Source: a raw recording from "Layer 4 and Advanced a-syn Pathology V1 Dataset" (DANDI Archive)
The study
Alpha-synuclein preformed fibrils, which seed Lewy-like aggregates, were injected into mouse primary visual cortex (V1), and neuronal calcium was imaged there in vivo to follow activity in layer 4 (3-6 months after injection) and, in other mice, at an advanced stage of pathology.

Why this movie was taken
It is one of many runs, with spontaneous activity or visual stimulation, collected across mice and ages. This is a spontaneous run in live Scnn1a-Cre:GCaMP8s mouse 1461, 3 months after injection; the file does not say whether it received fibrils or was a control. Two-photon imaging of GCaMP8s, targeted mainly to layer 4 excitatory neurons; it brightens when they fire and does not label aggregates. Left: fluorescence, fixed contrast. Right: rise above each pixel's 30th percentile in this clip, 0% (black) to +96% (white); fine speckle is noise, embossed edges are tissue motion. One imaging plane at 10 frames/s; 4 raw frames averaged per movie frame (0.4 s), so fast events are blurred. Clip 0-59.6 s, raw frames 1121-1720 of 3000, rigidly aligned, smoothed. No bleaching correction stated. Spatial scale not recorded; view may be rotated or mirrored.

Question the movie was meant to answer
What spontaneous calcium activity, if any, do labelled V1 neurons show, where and when?

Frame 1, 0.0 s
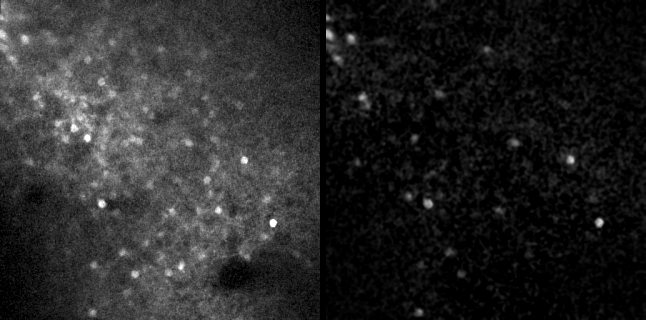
This is layer 4 of mouse primary visual cortex, where Scnn1a-Cre drives GCaMP8s mainly in excitatory neurons that receive thalamic input and pass it on, largely to layer 2/3. When such a neuron fires, calcium enters through voltage-gated channels and GCaMP8s brightens; the signal then falls over a few hundred milliseconds or more as calcium is cleared. With no stimulus presented, activity here should come from recurrent cortical circuits, ongoing thalamic drive and arousal. The run asks which cells fire, how often, and whether together. Seeded alpha-synuclein could alter this, but this animal's treatment is unknown and aggregates are unlabelled.

At the start, the network is sparsely active. Compact somata sit in a hazy mesh of labelled dendrites and axons, and the dark gaps are probably blood vessels or their shadows. Only a dozen or so cells rise clearly above their own baselines, scattered between silent neighbours, with a small group near the edge of the densest labelled region; the neuropil shows no widespread rise. Several bright somata show little or no rise, so their brightness probably reflects indicator level or sustained calcium rather than a new burst. One frame cannot tell whether the active cells are just starting to fire or already decaying.

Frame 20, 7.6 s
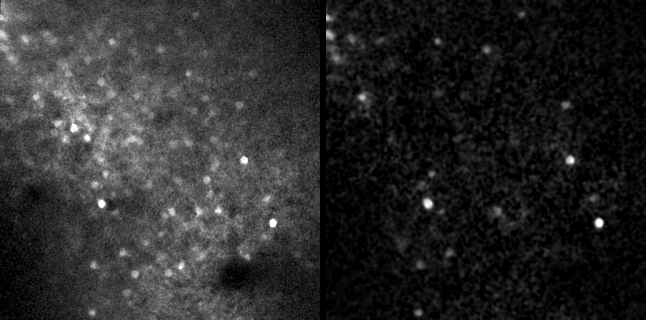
Layer 4 stays sparsely active, and the active set turns over cell by cell rather than in a shared burst. One soma near the large vessel-like gap dips early, then stays strongly elevated from about 2.4 s, which fits repeated firing that reloads GCaMP8s before calcium clears. Two other bright neurons fade and recover on different schedules: one is high at 5.2 s while the other is near its low, though both are strong at 7.6 s. Other cells take briefer turns, including a neuron that emerges by 2.4 s, peaks around 5–6 s and fades. One of the cells active at the start fades over several seconds, so it was probably near the end of an episode.

Neighbours stay quiet and the neuropil shows no clear sustained rise, arguing against a strong population event here. Each cell's own mix of recurrent and thalamic input probably sets its timing; slow declines may include dwindling firing as well as calcium clearance.

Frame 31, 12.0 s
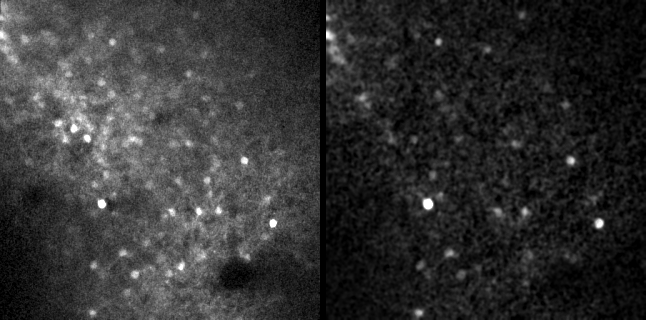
A layer 4 neuron that had been quiet fires a brief, strong episode, while longer-active cells follow their own courses. Its GCaMP8s signal is faint at 9.6 s, bright by 10.4 s and already falling at 11.2 s, though still raised at 12.0 s. A rise faster than the fall fits a short burst of spikes followed by calcium clearance. At the peak the signal also runs into short processes joining the soma, probably proximal dendrites where back-propagating spikes opened calcium channels; overlapping neurites from other cells could contribute. A dimmer neighbour is also raised from about 10.4 s, but it had flickered earlier, so shared drive is unproven.

Of the two neurons that were fading and recovering, one strengthens from 8.4 s and stays high, suggesting continued firing, while the other declines to a low near 10.4–11.2 s and partly recovers by 12.0 s. The neuron near the large vessel-like gap remains elevated. Their divergence, without a clear sustained neuropil rise, again favours cell-specific drive over a population-wide event.

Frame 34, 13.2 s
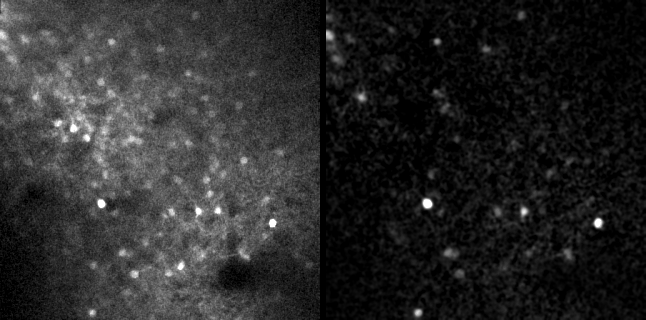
Layer 4 keeps handing activity from cell to cell, with neurons entering and leaving active periods on separate schedules. An isolated neuron, still clearly raised at 12.0 s, drops steeply by 12.8 s and is weak at 13.2 s, as expected if its spiking stopped and calcium was cleared. Meanwhile the central neuron that burst around 10.4 s fires again before its calcium is cleared: it falls to about 60% above baseline at 12.0 s, climbs to 85% at 12.8 s and starts down at 13.2 s. One of two close lower neurons also strengthens briefly at 12.8 s, so several cells probably received fresh drive without a common start. The two strongest cells remain high throughout, suggesting continued firing.

A soma at the rim of the large vessel-like gap, with a thin process, is raised at 11.2–11.6 s, weakens, and is raised again at 12.8 s. That flicker could be weak firing or small tissue movement. The fine tissue texture between active cells stays the same as in the opening seconds, so a change of imaging depth need not be invoked for the isolated neuron's fall. The neuropil shows no sustained rise, so turnover remains cell-specific.

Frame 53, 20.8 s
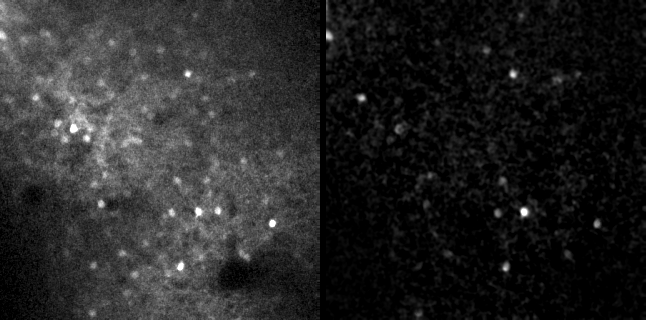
Layer 4's long-active neuron beside the densely labelled region winds down, showing that even persistent firing here is episodic, and then the tissue itself moves. That neuron is still high at 15.6 s, half as strong by 18.0 s and about 20% above baseline at 20.8 s. Its fall starts before the movement and is slower than GCaMP8s would probably follow an abrupt stop, so its firing probably tapered.

Other cells take turns first. A neuron at the lower margin peaks at 16.4 s and fades. In the central cluster, two nearby neurons both strengthen by 16.4 s, perhaps through shared input, then diverge: one stays high to about 18.4 s with signal in an adjoining process, probably a dendrite, while its partner is strongest at 20.8 s. A lower neuron is briefly raised at 18.0–18.4 s.

At 18.8 s somata double, as tissue displacement within the averaged frame would make them do; the mouse probably moved. Afterwards the fine texture between active cells no longer matches the first 18 s, so imaging depth probably changed and had not returned by 20.8 s. The late fall of the neuron near the large vessel-like gap, strong until 20.0 s, and the late brightening of a distant neuron therefore cannot be read as spiking alone.

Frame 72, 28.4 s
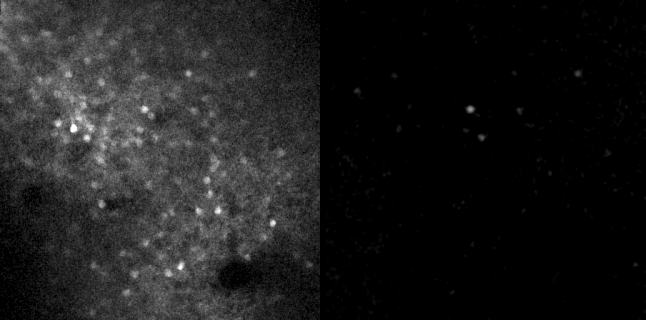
A different set of labelled neurons now carries the visible signal, but the swap coincides with a lasting change in the tissue being imaged, so it is not simply activity passing from one layer 4 group to another. Sixteen neurons that averaged about 40% above baseline in the first 18 s fall to about 1% by 25 s and stay there, while eight that had shown almost nothing rise to roughly 30–40%. Background texture changes with them and settles in a new state from about 24 s. Tissue shifting in depth after the movement at 18.8 s is the likeliest cause; a brain-state switch between ensembles is possible but would not readily alter inactive background.

Within this, single cells still show episodes. The central cluster's strongest neuron fades to 16% by 24.8 s, then rises again to about 60% at 25.6 s. The lower neuron holds to 22.8 s, and the one near the large vessel-like gap partly recovers to 22.0 s before fading. A neuron beside the densely labelled region jumps up at 22.8 s, dips at 25.6 s, and is strongest at 26.0–27.6 s before declining. Its rapid second rise, with the plane settled, favours firing. Near-silence at 28.0–28.4 s accompanies an 11% field-wide dimming, so it does not establish a quiet network.

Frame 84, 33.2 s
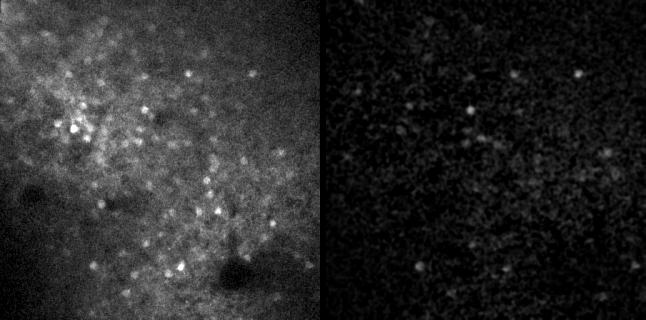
Layer 4 keeps its sparse turnover, and the neuron that was declining beside the densely labelled region restarts instead of ending its episode. Its GCaMP8s signal sinks to a low near 31 s, recovers by 31.6 s and is strong at 32.4–33.2 s, so renewed drive probably made it fire again before calcium fully cleared. Its weaker neighbour is most active at 29.2–31.2 s; an adjoining cell then peaks at 31.6 s, and a third farther along peaks at 32.4 s and weakens by 33.2 s. This order could reflect spreading recurrent excitation, but three cells could fall into sequence by chance.

A soma within the dense region is raised mainly at 30.8–31.6 s. An isolated neuron at the sparse lower margin rises by 31.6 s, peaks at 32.0 s, nearly fades at 32.8 s and returns by 33.2 s, more like two brief bouts than one held response. A distant neuron stays raised with fluctuations, suggesting repeated firing. The background texture holds steady through this stretch, so these changes are better evidence of firing than the earlier swap. The neurons that dominated the first 18 s remain at baseline. Diffuse signal at 29.2–30.0 s and again at 33.2 s comes and goes without a clear population event.

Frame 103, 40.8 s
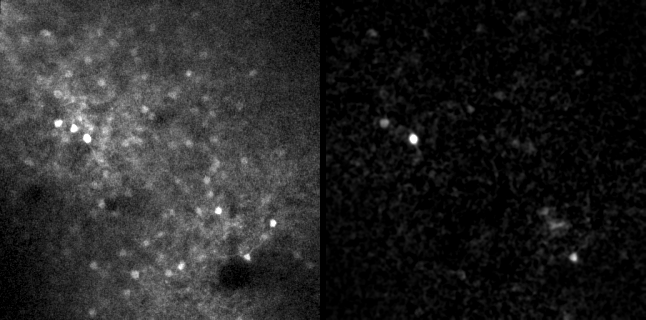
A neuron in the densely labelled region fires the strongest episode of the last several seconds, while cells that had been carrying the visible activity fade. Its GCaMP8s signal is at baseline at 39.6 s, halfway up at 40.0 s and near the display's ceiling by 40.4–40.8 s, with a faint adjoining process that is probably a dendrite. That speed fits a burst of spikes, and the modest rise in a nearby soma could reflect shared input.

Earlier, the isolated neuron at the sparse lower margin peaks near 34.4 s and fades by 35.6 s. A central-cluster neuron is raised briefly at 35.6 s and again at 37.6 s. The neuron beside the dense region sinks by 35.6 s, fires again at 38.4–39.6 s, then weakens, while the distant neuron stays raised until 39.6 s.

A soma at the rim of the vessel-like gap, about one soma-width from the one raised near 13 s, rises abruptly at 38.8 s, decays by 40.0 s and is high again at 40.8 s. Two brief bursts would fit, although the tissue moves slightly at 38.8 s. From 39.6 s most of the neurons seen since about 24 s dim together as background texture changes again, so a second depth shift probably accounts for much of that loss.

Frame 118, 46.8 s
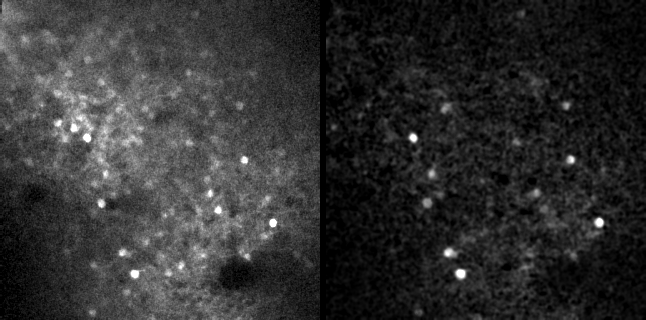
Layer 4 neurons become widely active over about four seconds, but nearly all the recruits are cells already seen firing in the first 18 s, returning as background texture moves partly back toward its opening state. Some of this build-up therefore probably reflects regained imaging depth as well as firing. At 41.6 s, the neuron in the dense region is almost the only strongly active cell. It stays high through 46.8 s, so its burst became sustained firing; its signal holds while the tissue changes and the vessel-rim soma fades and returns, so firing is the better reading.

Others join in turn. One on the sparser side flickers at 41.6 s, falls back, then climbs unevenly from 42.8 s. A lower neuron starts by 42.8 s, and the bright one near the large vessel-like gap jumps at 44.0 s. The lower neuron's close neighbour follows and is strong by 46.8 s. The sharper steps suggest real bursts, so growing arousal or thalamic drive amplified by recurrent excitation remains possible, but the order of joining cannot be separated from the tissue's return.

Diffuse signal starts to rise at 46.8 s around somata that remain dark, perhaps shared neuropil input, although the vessel-like gap brightens too.

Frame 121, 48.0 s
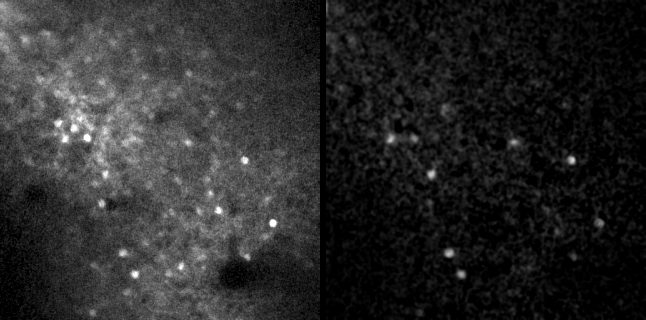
Layer 4's broad active period breaks up, and several of its cells drop within about a second, faster than they joined, though not all together. The dense-region neuron falls from 91% above baseline at 47.2 s to 42% at 48.0 s, the one near the large vessel-like gap from 77% to 39%, and the stronger of the close lower pair from 89% to 53%; its partner declines only a little. Such falls fit spiking that slows or stops while calcium is cleared, perhaps because a shared drive was withdrawn or inhibition caught up. Background texture is also beginning to change, so part of the fall could come from renewed tissue movement.

Diffuse signal peaks at 47.2 s, about 11% above its usual level and the largest such rise so far, lingers in patches between the central cluster and the vessel-like gap at 47.6 s, and is nearly gone by 48.0 s. Its timing suits shared synaptic and dendritic activity, but somata smear slightly and the gap itself brightens, so movement or scattered light could contribute.

Turnover continues: the sparser-side neuron dips at 47.2 s and recovers, while a soma beside the fading dense-region neuron emerges at 48.0 s, as two others strengthen. The first could be newly firing or newly in focus.

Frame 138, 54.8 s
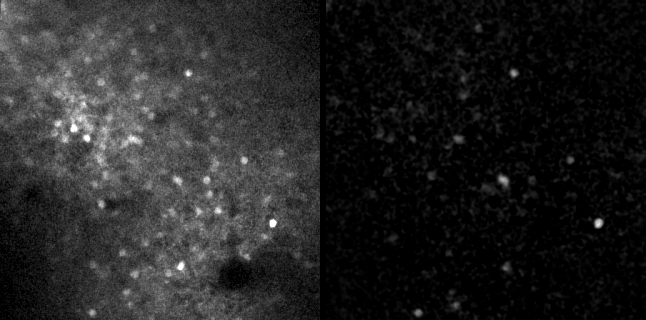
Layer 4 activity now concentrates in the densely labelled region, then breaks up into scattered single-cell episodes. From 48.4 to 50.0 s two neighbouring somata and a third just below them approach or reach the display's ceiling, and a weaker soma with an adjoining process, probably a dendrite, rises beside them while most distant cells are quiet. This local coincidence suits shared thalamic or recurrent input. Background texture then resembles that at 20–22 s, when the same four somata were weak or only modestly raised; a plane much like this one did not by itself make them bright, so firing is the better reading, including for the soma that emerged at 48.0 s. The group fades unevenly, mostly by 52.4 s, so firing ended cell by cell.

Elsewhere, a central-cluster neuron peaks briefly at 50.4 s and the sparser-side neuron fires again at 51.2–51.6 s. The bright neuron near the large vessel-like gap partly revives at 51.6 s, relapses, then surges to about 90% by 53.6–54.0 s, suggesting renewed spiking. A lower-margin neuron jumps from near baseline at 54.0 s. Another central neuron and a distant isolated one stay raised from 52.4 s, but texture leaves its 48–51 s state as they appear, so depth change may contribute to those weaker rises.

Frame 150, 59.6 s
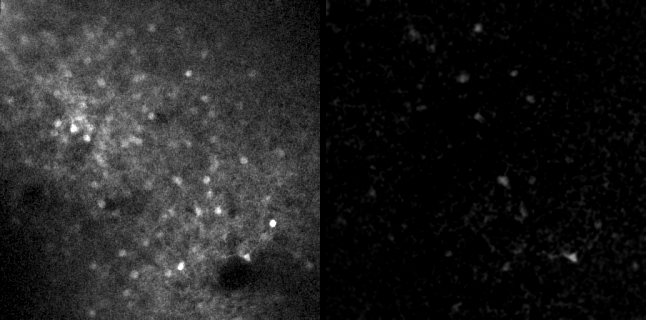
Layer 4 drifts back to low activity, with the strong cells winding down separately and only weak or brief replacements appearing. The bright neuron near the large vessel-like gap falls from about 70% above baseline at 54.8 s to near baseline by 58.0 s. That is slower than GCaMP8s would probably decay after an abrupt stop, so its firing likely tapered. The lower-margin neuron instead drops from 40% at 54.8 s to 14% by 55.6 s, fitting a sudden end to spiking.

The sparser-side neuron peaks briefly at 55.6 s. A neuron beside a small dark gap rises slowly from 56.0 s, peaks at 57.2 s and fades only partly, still weakly raised at 59.2 s. The central neuron sinks by 58.0 s, then partly recovers, probably through renewed firing.

The vessel-rim soma active around 38.8–40.8 s brightens abruptly with its process at 59.2 s. Background texture does not jump with it, so a brief burst is at least as likely as focus, although a small shift at the gap's sharp edge could mimic one. Weak diffuse signal around 57–58 s shows no strong population event. The slow, nearly field-wide quieting leaves most cells at baseline, and nothing here reports whether alpha-synuclein shaped the activity.

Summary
In layer 4 of V1, mainly excitatory neurons receive thalamic input and excite one another and layer 2/3. Spiking admits calcium, which GCaMP8s reports. With no stimulus, recurrent, thalamic and arousal-related drive probably set the activity.

Within stable stretches, a few neurons fire in episodes lasting about a second to many seconds, among mostly quiet neighbours. In the first 18 s, two strong neurons stay raised for long stretches while others take brief turns. At 18.8 s the tissue jolts, and by about 24 s one cohort has vanished and another appeared. Background texture outside active cells changes with them, and again around 40 s as the second cohort fades. From 42.8 s members of the first cohort return, becoming broadly active at 46.8 s as texture moves partly back. These swaps are therefore probably largely changes in imaging depth; axial shifts of several microns occur in behaving mice, although they alter whole somata less than small structures (PMC7318612). Better evidence of firing comes from fast rises: a dense-region neuron at 40.0–40.4 s, four dense-region somata together at 48.4–50.0 s, and the neuron near the large vessel-like gap at 44.0 and 53.6 s. Activity is low by 59.6 s.

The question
The movie answers this partly. Labelled V1 neurons are spontaneously active: strong, soma-confined rises occur across the field, sparsely and on separate schedules. The local group at 48.4–50.0 s is the best-supported coincidence, because similar background texture at 20–22 s did not show these cells bright. The wider build-up at 42.8–46.8 s and an 11% diffuse rise at 47.2 s could be shared activity, but both overlap with tissue change. Which cells are active when, across the whole minute, cannot be read directly, since a cell may leave the plane without falling silent. Spike counts and fast synchrony are blurred by averaging. One animal of unknown treatment cannot show any effect of alpha-synuclein. In other work, fibril-seeded mice had more spontaneous activity and synchrony in layer 2/3 of somatosensory cortex after nine months (PMC8643497), so uncorrected depth shifts could bias just the measures of interest.

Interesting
The two cohorts oppose each other over tens of seconds here, yet show no such opposition in a grating run of the same field. A depth shift explains this best; confidence is moderate to high. A brain-state switch is the alternative. Imaging several planes with a calcium-insensitive marker, while tracking running and pupil, would separate them.

Two close lower neurons are both strong at 46.8 s, but they do not look like a dedicated pair: their fast fluctuations correlate only weakly (about 0.27), no more than with several distant cells, and not at all in the grating run. Confidence is moderate, from two one-minute clips. All frames after neuropil and depth correction, against shuffled data, would test it.

Several somata stay bright in the fluorescence yet seldom rise far above baseline. They may have high indicator levels, or steady firing or raised resting calcium hidden by the percentile baseline. I am confident of the pattern but not its cause. A calcium-insensitive marker, targeted recording or calcium-lifetime imaging would separate these, and later histology could compare them with aggregates.

